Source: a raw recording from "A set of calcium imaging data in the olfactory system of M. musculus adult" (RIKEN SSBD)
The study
The authors use in vivo two-photon GCaMP imaging at several levels of the adult mouse olfactory system, and compare activity during nasal airflow (natural breathing, artificial sniffing or continuous flow) and during odors at several dilutions.

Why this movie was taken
It is one trial of many, collected to compare odor trials under periodic and continuous airflow; it was not chosen for what it shows and may be uneventful. It films olfactory bulb mitral/tufted cells (dendrites in glomeruli, inferred; GCaMP variant not recorded). From the file label, the odor is 'Hex' (hexanoic acid or hexanal) 1:100, with periodic airflow, one artificial sniff per 0.6 s (inferred). Odor onset at about 54 s is inferred from other trials; offset is unknown and there is no breathing trace. Both panels show the same 509 x 24 µm strip (0.66 µm per pixel, enlarged 3x). Top: fluorescence in gray. Bottom: dF/F against the mean of 47-52 s, blurred by 4 µm: black no change, red +30%, yellow +80%, white +150% or more, blue -25%, cyan -50%. Frames are 0.106 s apart, each the mean of 3 scans, covering 47.0 to 68.8 s of a 76 s recording. Motion and bleaching are not corrected.

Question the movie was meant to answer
Does calcium signal in the strip change with the periodic airflow or around the inferred odor time, and if so where, when and in which direction?

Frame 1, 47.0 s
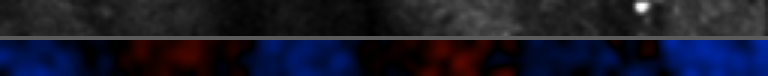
The strip probably crosses several glomeruli of the olfactory bulb, where the tuft dendrites of mitral and tufted cells receive glutamate from olfactory sensory neuron axons. From other work, each glomerulus gathers axons carrying one receptor type, so its tufts tend to act as a unit, while periglomerular and short-axon cells add inhibition within and between units. Synaptic currents and dendritic spikes let calcium in, and GCaMP reports it with a lag of tenths of a second. Airflow alone can drive this circuit, because many sensory neurons also respond to mechanical pressure. The trial tests whether an artificial sniff every 0.6 s paces the dendrites and how hexanoic acid or hexanal, expected near 54 s, changes that.

At 47.0 s, before the inferred odor, the dendrites are not all at the same level. Two patches of neuropil sit slightly above their own 47–52 s mean, while others, including the one at the end beyond the small bright body, sit roughly 5–12% below it. The patches are tens of micrometres wide, about glomerular size, which suggests units at different phases of the sniff cycle. One frame cannot separate that from spontaneous activity or tissue movement. The compact bright body, possibly a soma, stays near its mean.

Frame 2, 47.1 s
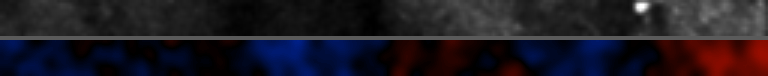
The tufts in the end glomerulus, beyond the compact bright body, probably have just taken in a synchronous burst of calcium. In about 0.1 s this neuropil goes from about 12% below its mean to about 12% above, across some 65 µm up to the edge of the strip. Such a broad, abrupt rise fits many mitral/tufted dendrites sharing one volley of sensory input, with spikes spreading through their tufts.

The other units do not join in: one mildly raised patch falls back to about its mean, the central one stays weakly raised, and the low patches stay low. This favours local activity over a strip-wide brightness change. The bright body and the neuropil texture hold their place, arguing against a large sideways shift, though a small focus change remains possible.

Odor is not expected for about 7 s, so a sniff or spontaneous activity could be the trigger. Repeats every 0.6 s would favour airflow.

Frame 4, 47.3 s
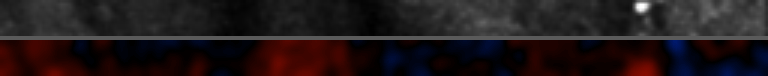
The glomerular units are out of step. The end glomerulus stays about 12% above its mean for roughly 0.1 s, then drops to near its mean by 47.3 s. Meanwhile the dim patch, about 8% below its mean at 47.1 s, climbs through it to about 8% above, and the neuropil at the opposite end also rises, already partly up at 47.2 s. The central patch dips slightly and partly recovers. Staggered sensory input to units preferring different sniff phases could do this. Tufted and mitral cells also differ: in anesthetized mice their baseline calcium locks to sniffing, and their membrane potential and spikes prefer different sniff phases [PMC7378796]. Periglomerular inhibition may sharpen the differences.

The end glomerulus falls quickly for a calcium signal, but its texture stays in register to within a fraction of a micrometre, so sideways movement is unlikely to be the cause. These swings are small, and only repeats about every 0.6 s would support airflow pacing.

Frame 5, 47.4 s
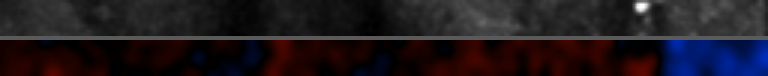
The end glomerulus keeps falling while its neighbours do not follow. Its tufts go from their mean to about 11% below it in about 0.1 s, and the raw fluorescence dims across the whole patch. The drop stops sharply just past the bright body, where the adjoining neuropil stays slightly raised, as expected if the edge marks a glomerular border.

Being below the mean need not signal active inhibition: a unit that rises with each sniff would have troughs below an average that includes its peaks. Low at 47.0 s, high at 47.1–47.2 s and low again now, this unit could be cycling, and a 0.6 s rhythm predicts its next rise near 47.7 s. A focus shift would have to dim this patch alone while the bright body and the tissue on its other side stay steady, so it is the less likely cause.

Elsewhere, the dim patch and the opposite end lose part of their rise, while the central neuropil becomes weakly positive, changes close to frame-to-frame flicker.

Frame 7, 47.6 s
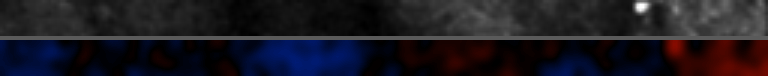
The end glomerulus is rising again, about on the sniff schedule. Its tufts stay about 12% below their mean through 47.5 s, then climb to about 7% above by 47.6 s, and their raw fluorescence brightens up to the same border beside the bright body. The previous abrupt rise came about 0.5 s earlier, so with 0.1 s sampling this fits a 0.6 s period and strengthens the cycling reading. Sniff-driven sensory input would explain it, but two rises cannot establish a rhythm.

The other units keep different timing. The central neuropil peaks weakly at 47.5 s and fades as the end glomerulus rises, while the dim patch and the opposite end sink 5–10% below their means. The dim patch was also low at the previous end-glomerulus rise, which hints at a stable phase offset between units, though these weaker changes remain near flicker.

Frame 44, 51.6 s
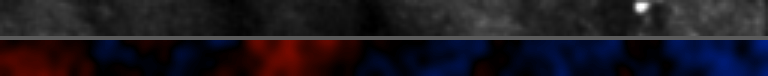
The glomerular units are still cycling in the same staggered way about 4 s later, most likely paced by the artificial airflow, with no lasting change before the inferred odor. The end glomerulus falls to about 16% below its mean at 51.1 s, climbs to about 15% above by 51.3 s, and is low again at 51.6 s. That peak falls close to seven 0.6 s periods after the first at 47.1–47.2 s, and the intervening peaks keep the same spacing. In another trial of this strip under continuous airflow the rhythm is absent, so it is not simply the animal's own breathing or heartbeat.

The phase offsets also hold: central neuropil peaks around 51.0–51.1 s, then the end glomerulus, then the opposite end and the dim patch at 51.4–51.6 s. The dim patch again rises as the end glomerulus falls. Different sensory latencies, mitral versus tufted timing and local inhibition could order the units this way.

A small spot beside the steady bright body cycles too. It lags the end glomerulus by about 0.2 s, as the neuropil just inside the bright body does, so it is probably a process of that unit.

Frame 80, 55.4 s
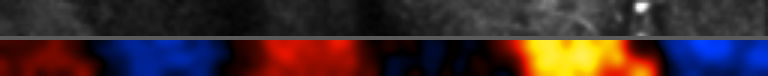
The dendrites of three glomerular units now respond strongly, most likely to the odor's first inhaled pulse, since all were near baseline at 54.7 s, about 0.7 s after the inferred onset. Until then the airflow-paced cycles had continued unchanged. The opposite-end tufts leap to about 90% above their mean within 0.1 s and reach about 120%. The dim patch and the unit just inside the bright body follow 0.1–0.2 s later, reaching about 70% and 140% or more. Receptors of differing sensitivity would produce such staggered latencies. By 55.4 s the opposite end has nearly recovered while the unit near the bright body remains about 80% up.

The neuropil between the opposite end and dim patch instead sinks about 12%. Inhibition by short-axon and periglomerular cells could do this, but so could reduced sensory drive: in other work, suppressed mitral/tufted calcium was nearly always matched by less glutamate arriving [PMC8059884]. The end glomerulus rises on its usual schedule to about 32%, roughly twice its earlier peaks, then falls about 20% below its mean, so the first pulse probably excites it modestly too.

Sharp borders and dendrites brightening in place argue against focus movement.

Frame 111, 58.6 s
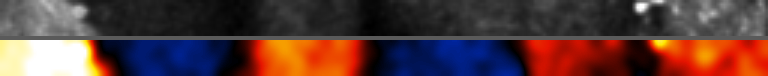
The odor response is redistributed among glomeruli and repeats every 0.6 s, as expected if odor reaches the epithelium in pulses. In another trial of this strip under continuous airflow the pulses kept the same rhythm, so the odor delivery itself is probably pulsed and these repeats do not require sniffs. The opposite-end tufts have become the strongest responders, swinging between about 30% and 150% or more above their mean, so calcium does not fully clear between pulses. The dim patch's peaks shrink from about 75% to 50%. The unit near the bright body, about 140% up at first, reaches 50% at 57.0 s and only about 20% by 58.2 s, probably through sensory adaptation, presynaptic inhibition of the sensory axons or growing lateral inhibition.

The end glomerulus is recruited from the second pulse at 55.5 s and now jumps from about 15% below its mean to nearly 70% above within 0.2 s, leading the other units.

Neuropil on both sides of the dim patch stays about 10% down, the central part newly so; inhibition or lost sensory drive could do this. A soma-like body bordering the opposite-end glomerulus, not visible in the first pulse, lights up with the second and then stays bright between peaks, perhaps a juxtaglomerular neuron clearing calcium slowly.

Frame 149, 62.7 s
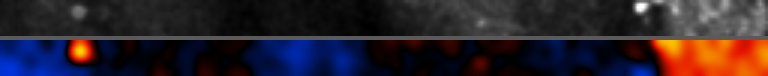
The odor drive has probably ended, leaving different aftereffects in each glomerulus while airflow still paces weaker cycles. The last odor pulse, the tenth, begins at about 60.3 s and fades by 61 s. The end glomerulus, which had reached 75–80% in the latest pulses, then misses one rise and stays about 25% below its mean until 61.3 s, before climbing from 61.4 s to about 44% up at 62.7 s. Its rises return on the earlier 0.6 s schedule. Inhibition may have cancelled one sniff's drive, followed by rebound, although a missed airflow pulse would look similar.

The opposite-end tufts, 150% or more above their mean at peaks, now stay about 10–20% below it through a whole sniff cycle. Lingering inhibition, post-spike hyperpolarisation or reduced sensory firing could hold them down.

The dim patch cycles only from about 10% below its mean back to it. The central neuropil rises from about 10% below to 10% above, peaking roughly 0.2 s after the dim patch, much as before odor. The neuropil between the opposite end and dim patch has lost its suppression and peaks about 10% up.

The end glomerulus cycles between about 25% and 44% above its mean, so its baseline, not its rhythm, has changed. The soma-like body remains about 60% up beside suppressed tufts, supporting a separate juxtaglomerular neuron with sustained activity or slow clearance.

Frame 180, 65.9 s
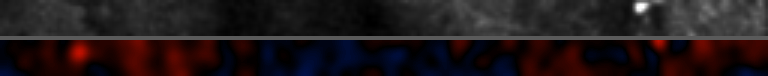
The bulb circuit is returning toward its airflow-paced state, which supports the odor having ended, though adaptation remains possible. The end-glomerulus tufts keep cycling with each sniff, but the floor of the cycle sinks from about 25% above their mean at 62.7 s to about 5% by 65.4 s, while peaks still reach 30–40%. The raised average is therefore fading slowly, as expected if after-excitation or residual odor drive wanes.

The opposite-end tufts are escaping their constant suppression, swinging from about 10% below their mean to about 2% above it by 65.9 s, as expected if inhibition or hyperpolarisation fades. The dim patch still ranges from about 12% below to its mean. The neuropil between these two, suppressed during odor, now peaks about 10% above its mean on most cycles.

The pre-odor order is back: this neuropil and, more weakly, the central neuropil peak first, then the end glomerulus, then the opposite end and dim patch. Stable sensory latencies probably set it. The soma-like body has faded from about 60% to nearly 20% up without clear cycling, consistent with waning activity or slow calcium clearance.

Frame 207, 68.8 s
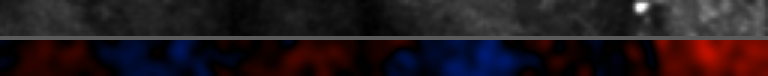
The glomerular units have almost returned to their pre-odor, airflow-paced rhythm, so the odor's aftereffects were temporary. The end-glomerulus tufts, which stayed above their mean almost throughout the cycle near 65 s, now fall to about 8% below it at 68.5 s and rebound to about 21% above by 68.7 s. Before odor they swung about 15% either way, so the cycle has its old size but still rides slightly high, and the after-excitation or residual drive has nearly gone. The dim patch rises from about 12% below its mean to 4% above, and the opposite end shows a similar recovery, consistent with fading inhibition or hyperpolarisation.

The order also holds: the neuropil on both sides of the dim patch peaks at 68.4–68.5 s, then the end glomerulus, with the opposite end and dim patch still rising at 68.8 s. Fixed sensory latencies probably survive the odor. The soma-like body, now only about 5% up, has recovered too.

A spot beside the bright body still dims as the end glomerulus rises, keeping its pre-odor lag. This timing fits a process of the neighbouring unit better than tissue movement.

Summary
The mitral/tufted tufts in this strip behave as separate glomerular units, each driven by its own sensory axons and probably shaped by local inhibition. From 47 to 54.7 s they cycled every 0.6 s with stable offsets: central neuropil first, then the end glomerulus (about 15% either way), then the opposite end and the dim patch. At about 54.8 s a first odor pulse strongly excited the opposite end, the dim patch and the unit near the bright body. Nine more pulses followed about 0.6 s apart, the last beginning near 60.3 s. Across them the opposite end grew to 150% or more above its mean, the unit near the bright body fell from about 140% to 10–30%, the end glomerulus grew from about 32% to 75–80%, and the neuropil flanking the dim patch sank about 10%. When the pulses stopped, the end glomerulus missed one rise, stayed about 25% below its mean until 61.3 s, then climbed to cycle at 25–44% above it. The opposite-end tufts sat 10–20% below their mean, and a soma-like body remained raised. By 68.8 s weak, staggered cycling had largely returned.

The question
Largely answered, in both parts. Before odor, the signal changes with the periodic airflow: the end glomerulus, dim patch, opposite end and, more weakly, other neuropil cycle at 0.60 s, each at its own phase. A second periodic-airflow trial of the same strip shows the same phases, and a continuous-airflow trial lacks the rhythm, so it is not simply the animal's breathing or heartbeat. Opposite phases, a steady bright body and stable tissue texture make movement coupled to the airflow unlikely. At about 54.8 s, close to the inferred odor time, four units rise and the neuropil between the opposite end and dim patch falls; the central neuropil falls from the second pulse. Aftereffects run in both directions from about 61 s. Odor pulses also come every 0.6 s under continuous airflow, so the odor itself is probably pulsed and this rhythm cannot be credited to sniffing alone. The second periodic trial repeats the main responses, but all trials are from one strip, there is no breathing or odor trace, and the true odor times are unknown.

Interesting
1. The soma-like body is not visible in the first pulse, lights up with the second at 55.5 s, then builds to a sustained signal that outlasts the neighboring tuft pulses and fades over about 7 s. The second periodic trial shows the same. It could be a juxtaglomerular neuron, such as an external tufted cell, that integrates pulses, or a cell that clears calcium slowly. I am fairly sure of the time course but unsure of the identity. Cell-type labelling and recording its spikes would separate these.

2. After the pulses stop, the end glomerulus first drops below its mean for about half a second, then stays raised for several seconds while the opposite-end tufts stay low. The drop and the rise return in the second periodic trial; with continuous airflow the drop is shorter and shallower, and the rise stays up without sniff cycles. Offset responses are known in juxtaglomerular neurons [PMC3578271], so inhibition followed by rebound is possible, but slow odor clearance could also contribute. Slow bleaching cannot produce opposite signs. Repeats with a measured odor trace, imaging of the sensory axons and local GABA receptor block would test it.

3. During the odor, the unit near the bright body weakens as the end glomerulus strengthens, in all three trials compared. In other work, glutamate input to mitral/tufted dendrites itself adapts in some glomeruli and builds up in others, and suppressed calcium is nearly always matched by reduced input [PMC8059884]. The change may therefore start before the tufts, by sensory adaptation or presynaptic inhibition, but its mechanism is a guess here. Comparing sensory axons with tufts across dilutions, under both airflow types, would show where it arises.

